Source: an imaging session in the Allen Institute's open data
# Inhibitory neurons in visual cortex keep track of where the stripes are, even after the mouse stops answering

Cortical inhibition is often pictured as a blanket. Interneurons pool the activity of their neighbours and return a signal that says how much is happening, but little about what. In this mouse most of them did rise together when the visual scene changed and when she moved. But the shared rise lay on top of a detailed pattern, which appeared within half a second of a change and survived her movements.

While a striped pattern stood motionless on the screen, the inhibitory neurons of primary visual cortex settled into a pattern of their own and held it for tens of seconds. Two gratings with the same orientation but differently placed stripes produced patterns as distinct, on average, as two gratings at right angles. One second of activity in 50 randomly chosen interneurons identified which of four gratings was showing nine times out of ten. The population went on reporting the screen through the last 20 minutes, when the mouse earned nothing.

## The circuit and the experiment

The upper layers of cortex contain several inhibitory families. Parvalbumin cells inhibit the cell bodies of excitatory neurons, somatostatin cells inhibit their dendrites, VIP cells mostly inhibit other interneurons, and neurogliaform cells supply slow inhibition, notably in layer 1. In this 12-week-old female, the calcium indicator jGCaMP8s was targeted to all inhibitory neurons, so any assignment of a cell to a family below is a guess.

The Allen Institute imaged eight planes, 40 to 320 µm deep, in a column 400 µm wide, about 11 times a second for an hour. This account follows 498 cell bodies. Activity is given as ΔF/F, the percentage rise in fluorescence above a cell's baseline.

The mouse was at the first stage of training in which she had to earn water by reporting a visual change. A stationary grating stayed on the screen with no blank intervals and from time to time turned by 90°. A lick within a second earned a drop, and a premature lick postponed the change. There were 295 changes, 20 of them with a free drop, and each grating stayed for 4 to 51 seconds (median 9.5).

The four gratings formed two pairs: 0° and 180°, taken here to be vertical, and 90° and 270°, horizontal. In the published protocol a black–white border lies at the centre of the screen (Groblewski et al., 2020), so a half turn should simply swap the black and white stripes. The images themselves were not available to confirm this.

She was a beginner. In the first half hour she answered 43% of changes, where her spontaneous licking would have caught about 21%. She never ran. Her wheel rocked back and forth and advanced only 1.5 metres in the hour.

## A change sets off a brief, widespread burst

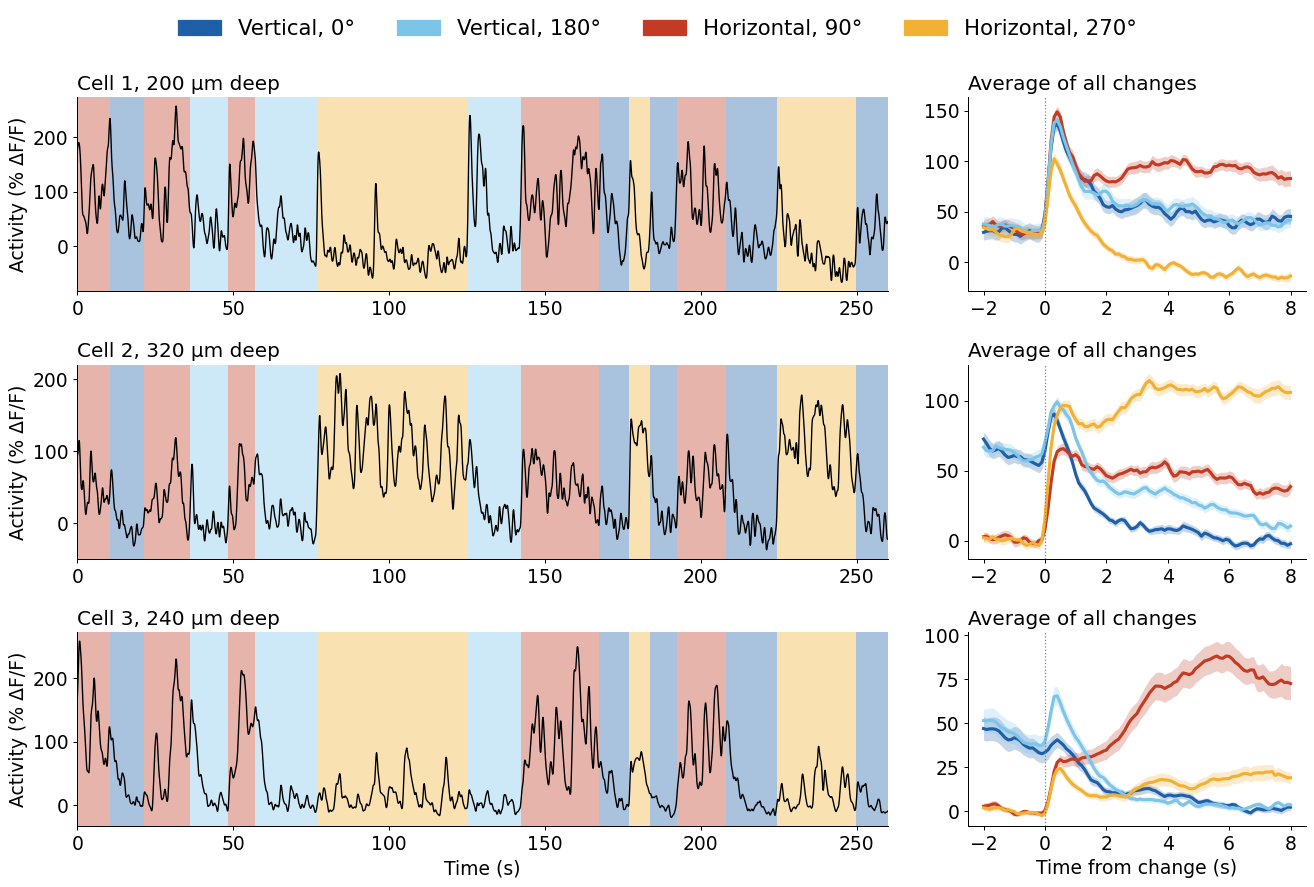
On average, a change excited 85% of the interneurons and suppressed 4%. The burst began within a tenth of a second, peaked at a quarter of a second and had fallen to half by about three quarters of a second. Of the excited cells, 92% rose for all four gratings. They rose by different amounts, however, and the first half second of population activity already identified the new grating 90% of the time. The burst was visual: it persisted when the mouse kept still, and was absent on sham trials in which nothing turned.

Deeper cells took the larger part. At 240 µm and below, 94% were excited, against 70% in the top 120 µm. The median response was 16% ΔF/F in the deepest plane and 6% near the surface. This fits the known flow of excitation upward from layer 4. Every turn of the grating brightens some parts of the screen and darkens others, so a cell pooling many inputs should always receive a push.

## What remains depends on where the stripes lie

As the burst drained away, the differences between gratings grew. Cell 1 in the figure burst for all four gratings, then settled at 93% ΔF/F under one horizontal grating and at −14% under the other. The vertical gratings left it in between, so its best and worst stimuli had the same orientation. Cell 2 had the opposite preference, and stayed high throughout one presentation lasting 48 seconds. Cell 3 was unusually slow. Its preferred grating first lifted it to about 29%, and after a pause it climbed to 88%, peaking 5.6 seconds after the screen last changed. Much of that climb came with movement: when the mouse kept still, it reached only about 34%.

These are extreme examples of a common property. From three seconds after a change onward, 82% of cells distinguished the members of at least one same-orientation pair, where shuffled labels gave 1% or less. Orientation mattered to 56%. For a typical selective cell, the best and worst gratings differed by 15% ΔF/F.

Stripe position accounted for 69% of the reproducible differences among the four held patterns (50% from the horizontal pair, 19% from the vertical), and orientation for 31%. That is close to the two-to-one split expected if the cells treated the gratings as four unrelated pictures. Preferences in the two halves of the session correlated at 0.86 to 0.90.

The 270° grating was the favourite of nearly half the selective cells. The surrounding mesh of inhibitory axons and dendrites showed smooth gradients of preference across the field, and by itself identified the grating about 90% of the time. Such shared biases would be expected if this patch of cortex viewed only a small part of the stripe pattern. Yet the cell bodies were individuals. Neighbours within 30 µm were barely more alike in their preferences than cells over 150 µm apart (correlations of 0.15 and 0.12). Such intermingled, opposite preferences are hard to explain by stray screen light or background glow, and the same number of cells was selective with or without correction for that glow.

The probable mechanism is uneven pooling. An interneuron whose strongest inputs favour light at one place and dark at another will inherit a preference for stripe position. Other work shows that individual parvalbumin cells most strongly inhibit the excitatory cells that drive them hardest and share their selectivity (Znamenskiy et al., 2024). Wiring of that kind could keep tailored inhibition on whichever excitatory cells a steady image is driving.

## A few dozen cells are enough, and the signal lasts

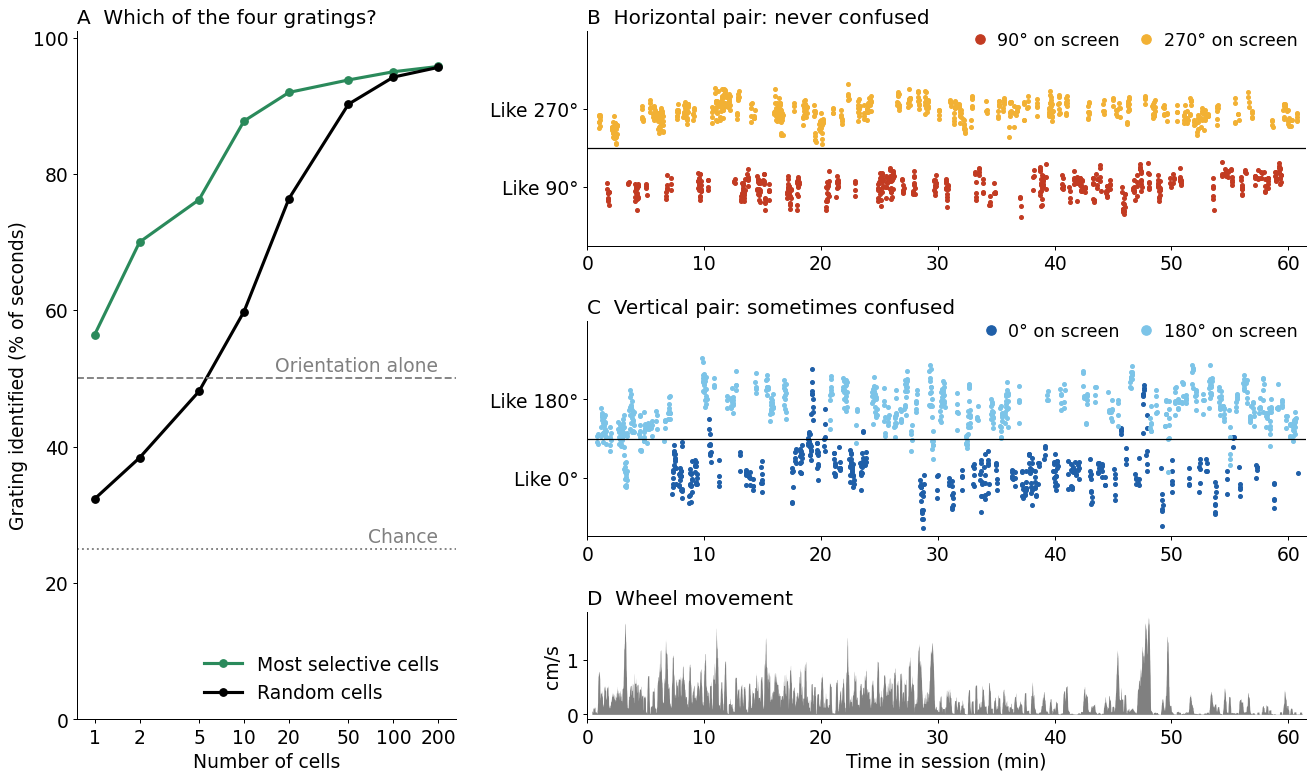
Once the burst had passed, one second of activity in the whole population identified the grating 97% of the time, on presentations the readout had not been trained on. Chance was 25%, and perfect knowledge of orientation alone would have given 50%. Ten random cells reached 60%, twenty reached 76% and fifty reached 90%. Ten of the most selective cells reached 88% (panel A).

The information was present at every depth and richer lower down. Thirty cells from layer 1, at 40 µm, gave 70%, while thirty from 280 µm gave 89%.

The held pattern showed little adaptation. Accuracy was 99% between 10 and 20 seconds after a change. In long presentations, the patterns for the two horizontal gratings were at least as well separated at 15 to 20 seconds as at 3 to 8. Body movement was not needed to renew the signal, since accuracy was also 99% when the mouse had been still for over ten seconds. Calcium from the burst could not last this long, so the cells are probably receiving continuous visual drive. Small, unmeasured eye movements may help to maintain it.

## The mistakes may come from the eyes

The population made only one kind of error. In 2,573 seconds it never mistook vertical for horizontal, and it never confused the two horizontal gratings (panel B). All 89 errors were confusions between the two vertical gratings (panel C). Beyond 20 seconds into a presentation, the horizontal gratings were still identified every time, while the vertical ones fell to 72%, almost entirely because of two long presentations.

The errors gathered in restless periods. They occupied 23% of the most restless tenth of vertical-grating time and 5% of the remainder. The two long presentations supplied 38 of them, but the contrast survived without those two (14% against 3%).

The vertical pair had the weaker signal to begin with, which explains part of its fragility. In a few episodes, however, the population swung all the way over to the pattern of the other grating, with no change on the screen.

Head-fixed mice are known to make mainly horizontal eye movements, of about 12°, when they try to turn their heads (Meyer et al., 2020). A sideways glance slides along horizontal stripes and changes little, but it crosses vertical stripes and can put black where white had been. In those episodes the interneurons may therefore have been reporting the retinal image correctly. This is a guess, because no record of eye position was available.

## A small movement recruits more cells than the stimulus does

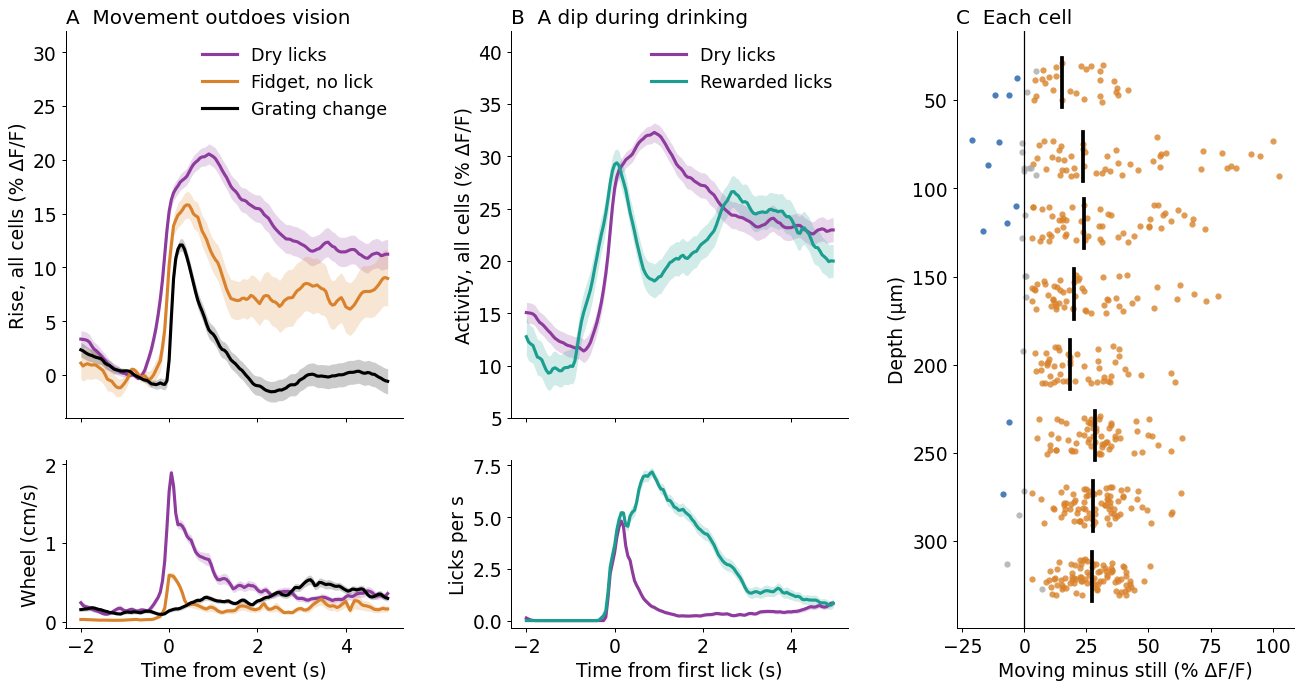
The mouse made 207 isolated bouts of dry licking, typically three licks and a jerk of the wheel, well away from any change or reward. These raised activity in 98% of the interneurons. The population rose by 21% ΔF/F at its peak, against 12% for a grating change (panel A). The rise began about 0.3 seconds before the tongue touched the spout.

Licking was not required. Fidgets with no lick, in which the wheel reached only about 0.6 cm/s, recruited 89% of cells. The cells that rose most for licks also rose most for fidgets (correlation 0.88), whereas their ranking for grating changes was quite different (0.37).

Over the whole session, 94% of cells were more active during movement than during stillness, by a median of 25% ΔF/F across all cells (panel C). One shared fluctuation accounted for 35% of all the variation in activity, and ten random cells told movement from stillness 88% of the time. Movement also enlarged the differences among the four held patterns about 1.5-fold, while largely preserving their shape, and the grating was still identified 95% of the time.

Deep cells responded fairly uniformly, and the extremes lay nearer the surface. Between 80 and 160 µm, 37 of 175 cells gained more than 50% ΔF/F with movement, yet their median response to a grating change was under 1%. VIP cells are likely candidates, being known to follow locomotion closely. Only 11 cells fell with movement, nine of them in the top 120 µm, and only five of the 11 fell before correction for background glow. The clearest, about 80 µm deep, lost 21% ΔF/F when the mouse moved but gained 24% at each change.

A shift of the brain under the microscope would not brighten nearly every cell in eight planes for seconds. The likelier source is arousal, carried by acetylcholine and movement-related input, which is known to act differently on different interneuron types (Bugeon et al., 2022). Eye movements across the stripes could add a visual component, though one movement made before any grating appeared also raised the population, by 32%. The notable point here is how little movement was needed. An experiment that sorted time into running and not running would have called almost this entire hour stationary.

## Drinking does not sustain the surge

If the interneurons followed the tongue, they would be most active while the mouse drank. They were not (panel B of the same figure). About a second after the first lick of a rewarded bout, she was licking six times a second and the population stood at 19% ΔF/F. At the same point in a dry bout she had nearly stopped, and it stood at 30%. During drinking, 356 cells were less active than after dry licks and 35 were more active. The population rose again at about 2.5 seconds, as drinking tailed off and she shifted on the wheel.

Differences in wheel movement explained only a small part of the gap, but water need not be its cause, because every reward followed a grating change. A change alone lowered later activity by only about 2% ΔF/F. Yet 18 dry bouts that began one to two seconds after a change stood at 23%, so a recent change may itself blunt the surge.

Only 27 cells, about 5%, were more active during drinking than after both dry licks and missed changes. Reward is known to recruit VIP cells across the cortex (Szadai et al., 2022), and these could be such cells, or could simply follow sustained licking. Most of the population seems to mark the start of an action or a shift of posture, and to care little about rhythmic licking once it is under way.

## The mouse gives up and the visual response does not

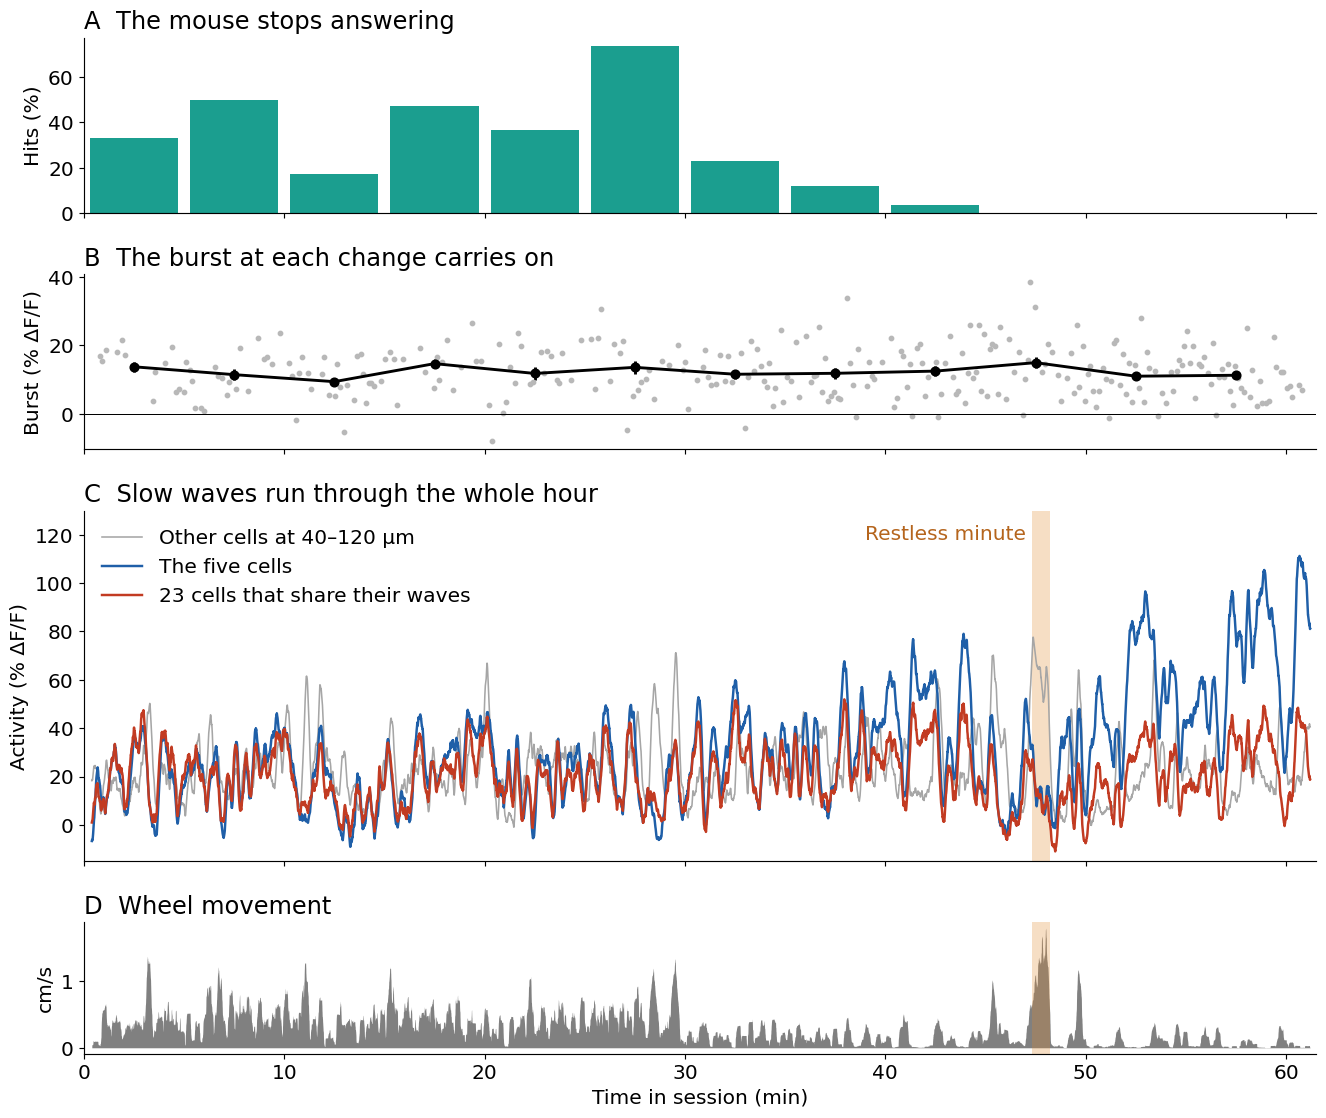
Performance collapsed after half an hour. From minute 41 onward the mouse answered none of 115 changes that could have earned water, and she left 7 of 11 free drops untouched for more than four seconds.

The burst did not weaken (panels A and B). It averaged 11.7% ΔF/F in the first half hour and 11.7% after she stopped. The same cells carried it, with response sizes correlating at 0.93 between the two periods. The population signalled 99% of the late changes, with about 2% false alarms overall, and identified the held grating 97% of the time.

In the first half hour, the burst did look larger on hits than on misses, 13.8% against 8.7%. But hits started from a quieter baseline, and licking brings its own surge, which begins before the lick. In the first 0.15 seconds, on trials without a fast lick, the difference shrank to 8.5% against 7.3%. This gap was not reliable for these 21 hits but was marginally so with nine later ones added, so a small link to perception remains possible.

The simplest reading is that at this early stage the burst is set mainly by visual input. Her failures probably arose in circuits that turn a seen change into an action, or from waning motivation.

## A scattered set of cells shares slow waves

Five superficial cells stood out for being much more active in late stillness than in early stillness, and for rising and falling together in waves lasting tens of seconds (panel C). Four lay about 80 µm deep, near the bottom of layer 1, and one at 120 µm. They were up to 370 µm apart, so they were not one cell seen several times. Their slow fluctuations correlated at 0.67 beyond what the population signal and the overall trend explained, against 0.02 for a typical superficial pair.

The waves were neither new nor confined to the surface. In the first half hour, 23 other cells between 40 and 280 µm already followed them closely, with correlations above 0.6. Around minute 47 the mouse became restless for a minute. The other superficial cells climbed to 63% ΔF/F, while the five sank to 17% and their 23 partners to 13%. They recovered after she settled.

The link to giving up is less secure. Resting activity in the five tripled, from 20% to 60% ΔF/F, but they were picked for that rise, and the focus appears to have drifted steadily. Nearly a third of superficial cells brightened markedly over the hour and as many dimmed. Measured against their own brightening baseline, the five only doubled. Their partners rose from 16% to 24%, and the remaining cells from 8% to 11%. Drift does not explain the waves, which brightening and dimming cells shared alike.

Some interneuron types are known to fire most in resting, synchronised states of cortex (Bugeon et al., 2022). A reasonable guess is that these cells belong to such types and follow slow swings of arousal through a shared modulatory input, though there was no pupil measurement to confirm her state. If the guess holds, a sparse set of interneurons registers the animal's quieter moments, during work as well as after it, while the population around them goes on describing the screen.

